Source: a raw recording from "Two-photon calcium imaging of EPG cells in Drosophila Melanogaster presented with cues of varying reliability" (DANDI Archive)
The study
The authors image EPG neurons, the head-direction (compass) cells of the Drosophila central complex, and ask how the reliability of cues shapes the head-direction signal and how cues are combined and learned. Flies receive a visual stripe and/or wind, in closed or open loop.

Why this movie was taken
It is one of many recordings and was not chosen for what it shows. A head-fixed adult female (fly 62, 60D05/GCaMP7f) walks on an air-supported ball while a bright stripe rotates in open loop, independent of her turns; its speed, direction and position are not in the file. GCaMP7f brightens with calcium, a proxy for activity. The protocerebral bridge, each half of which maps the full circle of directions, runs across the frame. Top: fluorescence. Bottom: rise above each pixel's 20th percentile in the clip; leftover brain movement also shows there. Two-photon, mean of 12 planes, two volumes averaged per frame, 138 frames over 0 to 29.88 s (about 0.22 s apart). Motion was corrected in-plane only (up to 7.3 raw px). Heading on the ball, logged each second to 27 s, goes from 0 to -593 degrees cumulatively, with brief reversals. No scale; the view may be rotated or mirrored.

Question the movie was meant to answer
How, if at all, does EPG activity across the bridge change while the stripe rotates and the fly turns?

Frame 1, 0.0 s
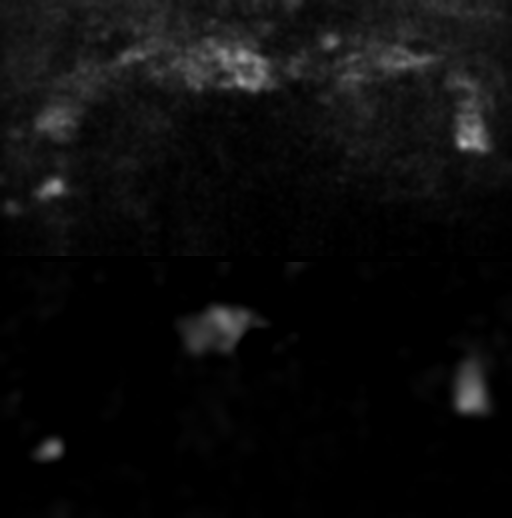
EPG neurons hold the fly's sense of direction as a ring attractor. Their dendrites tile the ellipsoid body, and each sends an axon to one glomerulus of the protocerebral bridge [PMC5440168]. From other work, local excitation and broad inhibition confine activity to one bump on the ring, which appears as a matching bump in each half of the bridge. Self-motion signals, carried partly by PEN neurons, shift the bump as the fly turns [PMC5440168], while visual ring neurons pin it to landmarks through plastic inhibitory synapses [PMC9729112]. Here the stripe ignores her turns, so the two cues conflict: the bump could follow the stripe, her turning, or a compromise.

At this moment the network already holds a localized heading signal. GCaMP7f is raised in the medial glomeruli of one half and at the lateral end of the other, while most of the bridge between them stays near baseline. That spacing, about one full map apart, fits two copies of one bump. A small bright spot lies beyond the first half's last glomerulus, so it is probably a neurite or cell body caught in this volume rather than part of the bump. Other glomeruli fluoresce in the upper view without a rise, so resting indicator signal probably dominates there. One frame cannot show which cue is in control.

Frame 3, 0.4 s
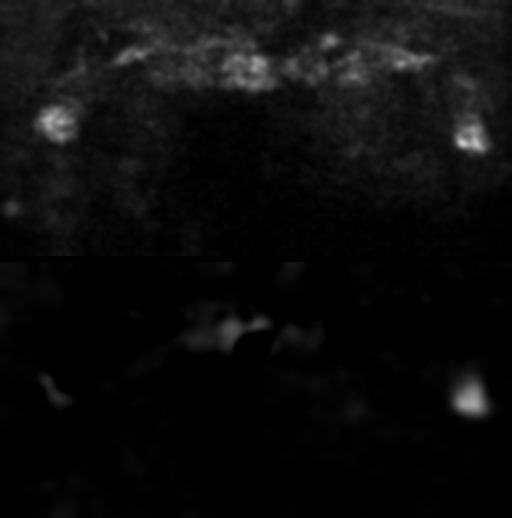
The heading bump has probably rotated slightly around the EPG ring, by about one glomerulus (roughly 45 degrees) or less. In the first half, the medial glomeruli lose calcium on their lateral side first, leaving a weaker rise nearer the midline. The other half's activity contracts into its lateralmost glomerulus, which stays strong, while its medial glomeruli rise faintly. These changes run the same way along the bridge, as expected when one ring bump moves and wraps in both maps. PEN drive during a turn or visual input from the stripe could do this, and so short a shift cannot separate them.

The first half's lateral glomerulus and the second half's medialmost one both gain about 70% in raw fluorescence. They hold the same place on the ring, so their joint gain fits the bump wrapping, although little of the first half's gain exceeds its baseline. The small spot beyond that lateral glomerulus vanishes within one frame, faster than GCaMP7f normally decays, so it was probably a structure that left the imaged volume; some of the earliest change in the glomeruli may share that cause.

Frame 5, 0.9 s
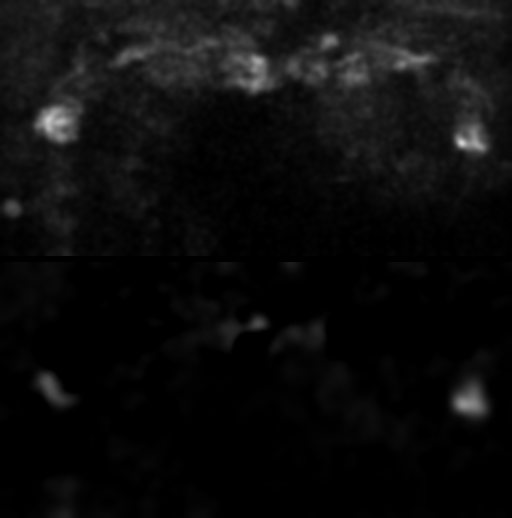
The EPG bump keeps rotating around the ring in the direction it started, so the small shift suspected earlier now looks like a real movement. The first half's medial glomeruli lose calcium steadily, leaving a small rise nearest the midline, while its lateralmost glomerulus gains calcium over the same half second. The other half does the counterpart: its lateral glomerulus dims slightly but remains strongest, and its medial glomeruli rise modestly, then hold. Each half is thus handing activity from one end of its map to the other, as expected when one ring bump crosses the maps' wrap point. Brain movement would not readily produce these matched gains and losses, though it may shape the narrow, curved rise at the first half's lateral end.

The overlap of old and new sites probably reflects the bump's width plus GCaMP7f's slow decay. The shift is still about one glomerulus, too little to tell turning from stripe drive.

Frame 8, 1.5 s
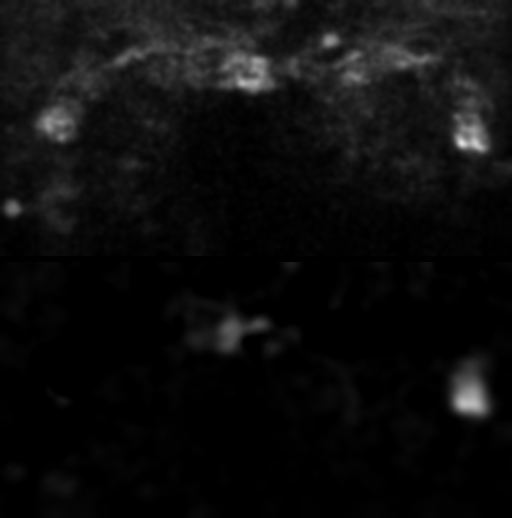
The EPG bump has reversed and is moving back around the ring toward where it began. The first half's lateral glomerulus steadily loses its calcium rise, which is almost gone by 1.5 s, while its medial glomeruli regain theirs and the rise spreads laterally from the midline. In the other half the faint medial rise fades, and the lateral glomerulus brightens and then extends medially into its neighbour. Both maps therefore shift the same way along the bridge, undoing the earlier handover across the wrap point. Such matched, gradual changes favour a real bump movement over brain motion.

The gains require renewed drive to these EPG neurons, so indicator decay alone cannot explain them. PEN input during a brief counter-turn could push the bump back, as could the stripe pulling it or drift between conflicting cues. The earlier rotation now looks like a short excursion of about one glomerulus rather than the start of sustained travel. Without finer heading or the stripe's position, its cause stays open.

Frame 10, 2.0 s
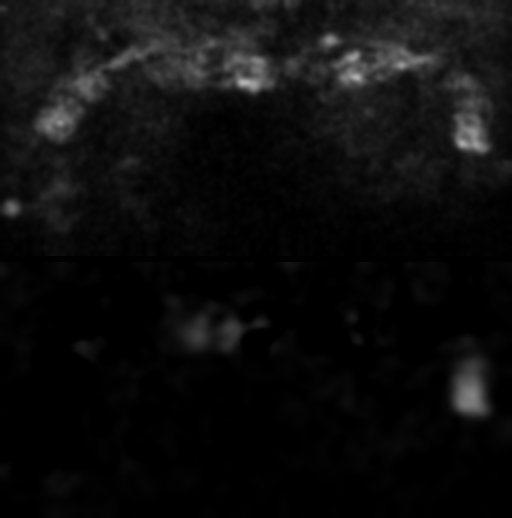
The EPG bump keeps moving in its reversed direction, with its activity now shared between neighbouring glomeruli. In the first half, the next glomerulus lateral to the medial peak gains calcium by 1.7 s and matches that peak by 2.0 s as the peak dims. In the other half, the lateralmost glomerulus holds until 1.7 s, then loses calcium mainly at its outer end, so its rise becomes more even toward its medial neighbour. The gain away from the midline in one map and the retreat from the lateral edge in the other are the same shift on the ring, probably less than one glomerulus.

The bump also looks weaker, partly because activity is appearing elsewhere. The first half's second glomerulus from the lateral end gains about 60% in raw fluorescence between 1.5 and 2.0 s, and the second half's medial glomeruli brighten with it, although neither yet stands above its clip-wide baseline. These sites hold the same place in the two maps, so a weak second focus on the ring is a better reading than out-of-plane movement. Conflicting cues could split drive in this way; which one is responsible remains unresolved.

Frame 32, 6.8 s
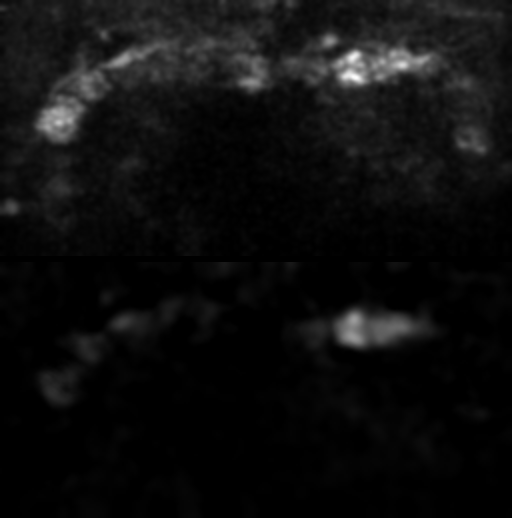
The EPG network has moved its bump to a different part of the ring, and the handover looks more like a jump than a sweep. Until 3.3 s activity wobbles across the wrap point. At 3.5-3.9 s new activity appears in the first half's second glomerulus from its lateral end and the second half's medial pair, while the old sites are still lit and the lateralmost glomerulus between them is at its lowest. The old sites then fade, and from 4.8 s the new sector dominates both maps. Because both switch together, this is real reorientation. Such coexistence fits input recruiting a new place on the ring, as a stripe would, better than PEN neurons pushing the bump along.

The bump strengthens, the second half peaking near 5.2 s, so its weakness at 2.0 s was temporary. From 5.0 to 6.1 s it drifts medially in the first half and laterally in the second, the direction of the first excursion, with a faint tail reaching farther along both maps. By 6.3 s it has slipped back into the first half's lateralmost glomerulus and the second half's medialmost one. At 6.8 s the second half's medial pair brightens again. The first half's lateralmost glomerulus remains bright in the upper view and shows little rise mainly because its baseline is high, so the halves are less unequal than they appear. The driving cue remains unproven.

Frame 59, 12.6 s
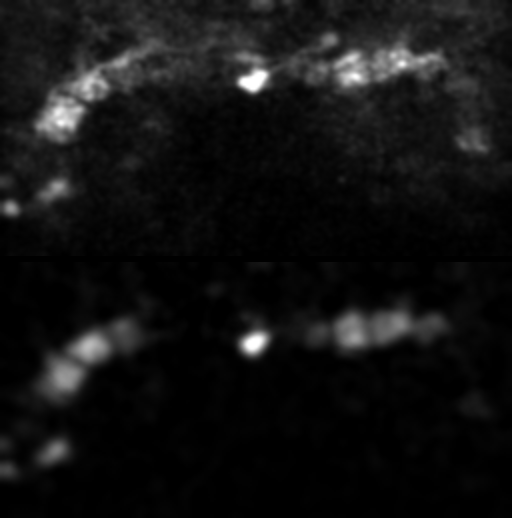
The EPG bump is now swinging with a steady beat of about 2 s, and it ends in much the same sector as at 6.8 s. Between 7.4 and 9.2 s it probably makes a complete circuit of the ring. Activity leaves the first half's second glomerulus and the second half's medial pair, crosses the first half's medial glomeruli and the second half's lateral arm by 7.6-7.9 s, wraps into the first half's lateralmost glomerulus by 8.3 s, and is back in its starting sites by 9.2 s. The log shows only about 40 degrees of turning each way in that time, so integrated turning alone cannot account for it.

The swing then continues mostly within one or two glomeruli. The first half's lateralmost glomerulus and the second half's medialmost one peak together near 8.3, 10.3 and 12.2 s; the neighbouring pair in each half peaks between, at 9.4 and 11.3 s, and recovers by 12.6 s. A constantly rotating stripe is the likeliest pacemaker. In other recordings from this dataset another fly shares this beat, while this fly shows a slower one, so the rhythm appears to go with the stimulus rather than the animal.

A compact site at the midline has become intensely bright, dipping at 11.3 s and recovering as the bump moves laterally. Neighbouring medial glomeruli show no comparable rise, whereas a spot beyond the first half's lateral end brightens with it. It is therefore probably a separate neurite or cell, with depth drift possibly adding to the rise.

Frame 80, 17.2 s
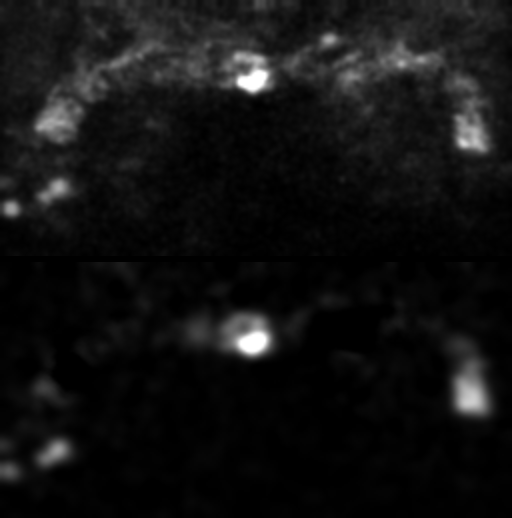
The EPG bump has left its usual sector by probably two to three glomeruli (about 90-135 degrees), ending near its place at the start of the clip. Before this the 2 s swing continued: the first half's second glomerulus and the second half's medial pair peaked near 13.3 and 15.3 s, and the first half's lateralmost glomerulus near 14.2 s. By 15.9 s activity steps into that lateralmost glomerulus and the second half's medialmost one. It stays there until about 16.8 s, then leaves as calcium builds at the second half's lateral end and the first half's medial end.

The net change fits a wrap in the direction of the 1.5-2.0 s shift. However, the second half's next medial glomerulus brightens briefly at 16.6-16.8 s, so a mostly dim trip the other way is not excluded. The log records only about 30 degrees of turning from 15 to 17 s, too little for this step at ordinary gain unless she turned back and forth within a second. The passing stripe pulling the bump through ring neurons is therefore more likely than PEN drive alone.

The first half's medialmost glomerulus now fills in around the compact midline site, which was bright beforehand, so that site is probably a separate neurite or cell.

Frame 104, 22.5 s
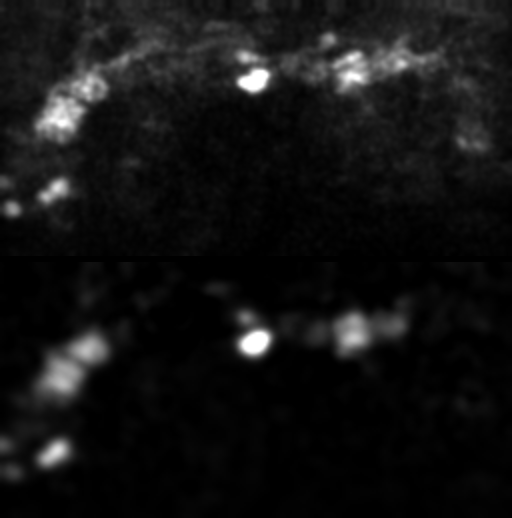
The EPG bump has returned to the ring sector it held near 6.8 and 12.6 s. The first half's two lateral glomeruli are active with the second half's medial group, while the former sites, the first half's medial end and the second half's lateral end, are weak.

It did not stay at the 17.2 s site. By 17.9 s it is back in the first half's lateralmost glomerulus and the second half's medialmost one, and by 18.5-19.0 s it is again at the second half's lateral end. At 19.2-19.4 s the first half's second glomerulus and the second half's medial pair light up while that lateral end is still bright, so the bump again seems to hand over by a jump. From 19.6 to 20.5 s it settles at the first half's lateral edge. It then edges back toward the wrap point by 20.9 s, reappears one to two glomeruli along at 21.2-21.4 s before the old sites have cleared, returns to the edge by 21.8 s, and spreads again by 22.5 s.

The matched changes in both maps favour real movement. The beat remains near 2 s although less even, as expected if a regularly passing stripe repeatedly pulls a bump whose own position is also shifting. Turn signals through PEN neurons could supply part of that shift.

The midline site stays bright while the bump changes position, supporting a source largely separate from it; it is near the display limit, so small dips may be hidden.

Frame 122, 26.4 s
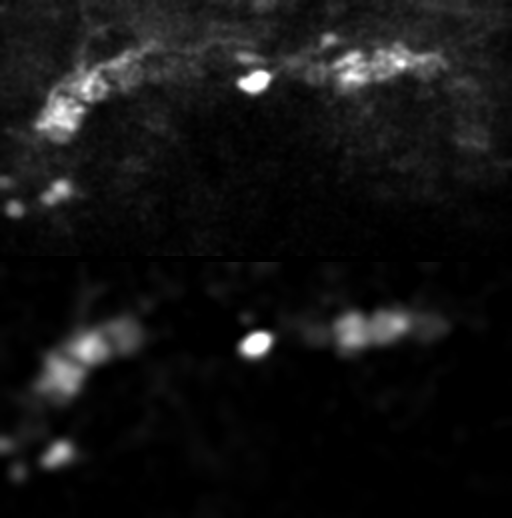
The EPG bump ends in almost the same ring sector as at 22.5 s, slightly broader, after two more beats of its roughly 2 s swing. After spreading along the first half's next glomeruli and the second half's medial pair near 23 s, it returns to the first half's lateralmost glomerulus by 23.8-24.0 s. By 24.4 s it shifts medially in the first half and laterally in the second, and at 25.1 s the first half's lateralmost glomerulus is near its lowest while its next two peak. It then reverses: by 25.7 s that lateralmost glomerulus is strong again, before activity spreads back by 26.4 s.

The second half makes the matching move each time. At 25.7 s its medial pair is weak, but its medialmost glomerulus, the counterpart of the first half's lateralmost, has nearly tripled since 25.1 s. The fall at the abandoned sites is no faster than GCaMP7f allows, so the swing needs no brain movement to explain it. The midline site dims toward 25.1 s and rebrightens as the bump moves laterally, as does a spot beyond the first half's lateral end; a neurite active with the bump or shared movement could do that.

Her logged turning exceeds one and a half circles by 27 s, yet the bump revisits this sector. Faithful tracking of a rotating stripe would carry the bump around the ring, so the stripe seems to tug it rhythmically rather than hold it here; an uneven ring map or competing turn signals may favour this sector.

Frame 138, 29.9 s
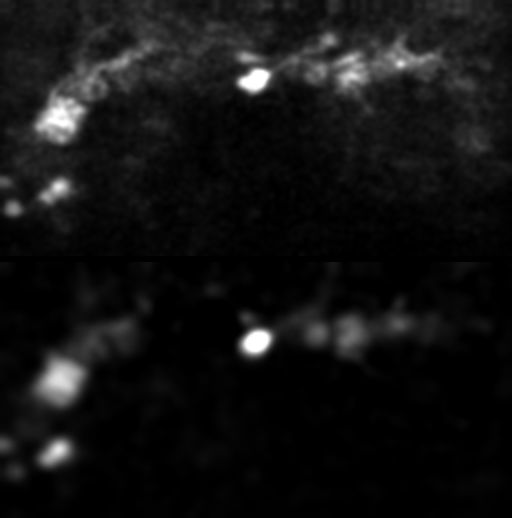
The EPG signal keeps its beat to the end and finishes about one glomerulus lateral of its 26.4 s position. At 27.3 s the first half's second glomerulus and the second half's medial pair lead. By 27.9-28.1 s activity is mainly in the first half's lateralmost glomerulus and the second half's medialmost one. By 28.8-29.0 s the first half's next two glomeruli take over while the second half strengthens and shifts laterally, as one moving bump would do. By 29.4 s the pattern largely reverses, and it holds to 29.9 s.

This is the same roughly 2 s alternation seen since the early seconds, and it is probably real. It is confined to matched places in the two maps, tissue around the bridge hardly shares it, and the return takes about 0.4 s or more, slow enough for GCaMP7f to clear. The midline site and the spot beyond the first half's lateral end dim and rebrighten with it, as does a fine process beside the midline that may supply the second half's medialmost glomerulus; some depth movement therefore remains possible.

So regular a beat, alongside uneven turning, points to the rotating stripe as the pacemaker acting through visual ring neurons. The stripe was not recorded and heading was logged only once a second, so turning in time with it cannot be excluded.

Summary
EPG neurons hold head direction as one activity bump on the ellipsoid-body ring, copied into each half of the bridge. From other work, local excitation and broad inhibition keep the bump single, PEN neurons shift it as the fly turns [PMC5440168], and visual ring neurons tie it to landmarks [PMC9729112]. Here the stripe and her turning conflict.

The main event is a rhythm. Throughout the clip activity alternates about every 1.9-2.0 s between the first half's lateralmost glomerulus, with the second half's medialmost one, and neighbouring or wrap-point sites in both maps. On top of this the bump's average place shifts. It began in the first half's medial glomeruli and the second half's lateral end, then handed over at 3.5-4.8 s, in a jump-like way, to the first half's lateral glomeruli and the second half's medial ones. It probably circled the ring once at 7.4-9.2 s, returned to near its starting sector at 17.2 and 18.5-19.0 s, and spent the remaining time swinging by one or two glomeruli around the other sector.

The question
Largely answered for what changes, and in part for why. A localized bump moves, and the two bridge halves move together with a regular beat near 0.5 per second. The stripe is the likeliest pacemaker. Another fly in the dataset shows the same beat. This fly in a second recording, and a third fly, share a slower one of about 3.8 s, which continued in that third fly while it barely turned. A fourth shows slow full circuits, and a closed-loop recording lacks either beat. If one beat is one stripe revolution, the stripe here turns at roughly 185 degrees per second.

The bump does not simply follow either cue. Her 593 degrees of turning is uneven and too slow for the 7.4-9.2 s circuit, and most beats swing the bump rather than clearly carrying it around. Partial visual capture, with turn signals shifting the average place, fits best. The stripe's position is missing and heading was logged once a second, so turning in time with the stripe cannot be excluded. Depth movement may add to some changes, but tissue around the bridge hardly shares the rhythm.

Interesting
1. The bump seems to be tugged by a stripe too fast to follow faithfully. Activity sometimes appears at a new place while the old one is still lit (3.5-3.9 and 19.2-19.4 s), and the order in which glomeruli peak is not constant. Confidence in the rhythm is high, in stripe control fairly high, and in the mechanism low. Aligning every frame to a logged stripe at several speeds, with faster heading, would test it; darkness should abolish it.

2. A compact midline site is weak early, lowest near 6 s, and climbs to the display limit by about 16 s, dipping when the bump moves away from the first half's lateral edge. A spot beyond that edge rises with it, and in this fly's other recording both start bright and fade together. They could belong to one 60D05 cell or drift together through the imaged depth. A calcium-independent red marker and single planes would separate these.

3. The bump favours one sector (6.8, 12.6, 22.5, 26.4 s), which a faithfully tracked rotating stripe would not predict. Uneven ring-neuron synapses, turn signals or an attractor bias might hold it there. Apparent inequality between the halves is weaker evidence, because constantly active glomeruli have a high baseline and show little rise. Confidence is low; repeating the rotation in both directions and in darkness would test it.

